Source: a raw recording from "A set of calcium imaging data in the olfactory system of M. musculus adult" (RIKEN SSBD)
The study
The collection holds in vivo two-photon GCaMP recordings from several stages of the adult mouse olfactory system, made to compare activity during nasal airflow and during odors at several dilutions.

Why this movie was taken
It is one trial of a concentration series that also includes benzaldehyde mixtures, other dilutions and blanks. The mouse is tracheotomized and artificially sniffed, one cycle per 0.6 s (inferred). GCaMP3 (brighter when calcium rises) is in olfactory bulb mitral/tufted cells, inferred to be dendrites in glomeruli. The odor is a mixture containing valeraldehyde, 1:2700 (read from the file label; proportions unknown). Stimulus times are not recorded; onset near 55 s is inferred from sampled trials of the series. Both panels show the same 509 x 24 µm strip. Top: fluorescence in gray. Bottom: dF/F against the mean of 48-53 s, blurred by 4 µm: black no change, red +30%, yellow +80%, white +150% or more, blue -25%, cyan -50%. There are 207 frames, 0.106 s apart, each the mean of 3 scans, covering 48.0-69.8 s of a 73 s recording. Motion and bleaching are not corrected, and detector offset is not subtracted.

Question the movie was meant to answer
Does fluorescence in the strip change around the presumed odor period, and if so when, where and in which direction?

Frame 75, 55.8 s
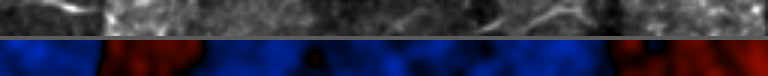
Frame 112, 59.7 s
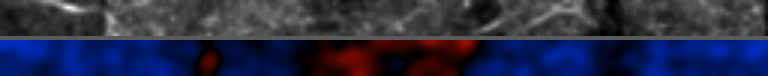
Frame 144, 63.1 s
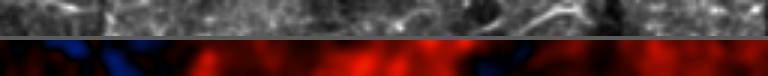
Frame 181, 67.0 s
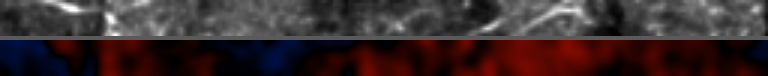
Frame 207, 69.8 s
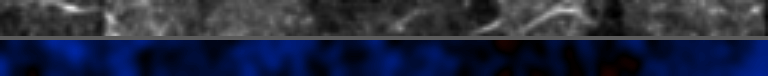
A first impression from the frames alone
Middle tufts invert: suppression during the presumed odor, then a larger overshoot near its presumed end. Seen: the middle falls below its baseline mean from about 54.9 s and returns near the mean by about 58-59.5 s. It climbs from about 60.8 s, peaks at 61.8-62.4 s at about 42-45% above baseline, then fades over about 5 s. The overshoot is several times larger than the preceding dip and is the largest signal in the strip. Earlier notes say other odor trials repeat it and a blank lacks it. Inference: an odor-off response, from post-inhibitory rebound, release from interneuron inhibition, or late sensory excitation. In such tufts the off phase would carry more signal than the on phase.

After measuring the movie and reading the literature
Odor-suppressed smell-circuit patch lights up when odor ends
In one mouse, the output-cell branches in the middle of the imaged strip of the olfactory bulb dim slightly during each of four odor trials, brighten strongly about when the odor is thought to end and stay bright for seconds, and do not do this in the one no-odor trial.

What is missing comes first. There is no stimulus trace, odor duration never varies, and no sensory-axon, glutamate or drug recording exists. The pattern can be counted; its cause cannot be tested here.

The pattern is real. In the main movie the dendrites of area M2 fall about 8% below baseline during the presumed odor, recover by about 59-60 s, climb from 60.9 s, peak near +39% (smoothed) at 62.2 s and fade over about five seconds. Its left neighbour M1 follows at half the size. Lateral movement is at most 0.2 µm, no frames repeat, and some neighbouring areas stay flat or go the other way. Blur and averaging are far smaller than the event; detector offset makes the percentages uncertain.

It appears in 4 of 4 odor trials, from two mixtures at two dilutions, with similar maps (correlations 0.83-0.99), and in 0 of 1 blanks, where M2 stays within about 2%. All come from one mouse and one field. In the blank M1 sags by 4-6% and shows a one-sniff blip near 61.5 s, so part of M1's dip may be valve or airflow.

In the three trials with driven areas, their drive collapses in the bin starting at 61.2 s and M2 steps up in that same bin. M2 is already slightly raised one bin earlier in 4 of 4 trials, but in one of them the driven areas are declining too, so a lead over odor end is not established.

Two mechanisms remain nearly level. Release from inhibition is favoured by the step, and by a mostly tonic rise beneath a restored sniff rhythm (size near baseline in 3 of 4 trials). Against it, the most suppressed area, G4, overshoots little; one trial overshoots with no clearly excited area in view; and sniff modulation grows in M1 after benzaldehyde. Late or lingering sensory input is favoured by persistence: 1, 11, 14 and 33% remain at 68-70 s, more at the stronger dilution in both pairs. Yet this order also follows file number, so concentration and trial order cannot be separated. Sensory input can itself be tonic (PMC8059884).

The phenomenon is known. PMC13066794 reports, with the same kind of dendritic imaging, off responses anticorrelated with on responses, mentions rebound excitation after suppression and proposes release of inhibition. It used awake mice and single odors at fixed concentration. What is left as new is mixtures, two dilutions and a fixed sniff, which makes sniff bursts (PMC3610170) an unlikely cause. The likely source paper could not be opened and may plot these traces. Useful next tests are odor-duration changes with a photoionization trace, randomised trial order, and axon or glutamate imaging in M2.

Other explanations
1. Late, tonic or lingering sensory excitation, including unmasking as the concentration falls through a range that excites this area (about 43%, hardly separable from release). For: M2 signal left at 68-70 s is +0.01 (Val 2700), +0.11 (Val 900), +0.14 (Bz 2700), +0.33 (Bz 900), with near-constant peak height; G5 also keeps a weakly sniff-modulated pedestal after benzaldehyde; glutamate input to these dendrites can be tonic, and suppressed calcium rarely occurred with excitatory glutamate (PMC8059884). Against: step aligned with loss of drive, same map for two mixtures. Caution: persistence also falls steadily with file number (26, 27, 31, 32), so trial order is confounded with concentration and odor. No sensory-axon movie was available to test this.

2. Delayed response to odor onset, unrelated to offset (about 8%). For: duration never varied, early creep upwards. Against: the step in the same bin as loss of drive in 3 of 3 testable trials.

3. Valve or airflow change as the full cause (under 3%). For: one-sniff blip near 61.5 s in the blank. Against: blank M2 off-window +0.004 against +0.24 to +0.35.

4. Motion, bleaching, haemodynamics or display (under 2%). Against: local, neighbours flat or opposite, sub-micron lateral shift, absent from the blank. No calcium-insensitive channel exists to exclude it fully.

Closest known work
PMC13066794 (opened in passages; post-odor dynamics in mice and locusts, iScience 2026): the closest. Same: two-photon imaging of mitral/tufted dendrites by glomerulus; off responses anticorrelated with on responses and long-lasting; names 'rebound excitation of glomeruli after suppression during odor presentations'; proposes release of odor-evoked inhibition. Differs: awake mice, GCaMP6f, single odors at fixed concentration; says mixtures and concentration ranges remain to be tested. Left as possibly new here: mixtures, two dilutions and a fixed artificial sniff, in one area of one mouse.

PMC4219419 (opened): mitral cells occasionally showed off responses; none detected in almost 1000 external tufted cell-odor pairs.
PMC3578271 (opened): juxtaglomerular off responses shift with odor duration, the test lacking here.
PMC8127944 (opened): cites inhibition-induced rebound excitation in tufted cells and extends its response window by 1 s for it.
PMC6397952 (opened): some mitral/tufted cells signal concentration decrements.
PMC8059884 (opened): calcium suppression usually accompanies glutamate suppression; tonic glutamate responses exist.
PMC3610170 (opened): apparent offset responses in awake mice can come from sniff bursts; here the rhythm is constant at about 0.598 s.
PMC11908152, PMC5719977, PMC7335155, PMC6597857 (opened): related suppression, adaptation and mixture work; no matching result in the passages read.

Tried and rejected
Global artefact: rejected by neighbours flat or opposite and by sub-micron shift. Off size set by dip depth across areas: rejected, G4 dips deepest and rebounds little. Sniff-rate change: rejected, period 0.5975-0.5983 s in all four odor trials. Valve blip as whole cause: rejected by amplitude and duration. Treating the middle as one unit: rejected, because M1 has a smaller overshoot in 4 of 4 trials, lags its baseline sniff phase by about 50-65 degrees during odor in 4 of 4, and partly dips in the blank. A clear lead of the rise over odor end: not established, at most one 0.6 s bin. Concentration setting duration: not established, confounded with file order. Opening a further movie failed. The last search was refused for quota, so sensory-neuron rebound was not searched fully.

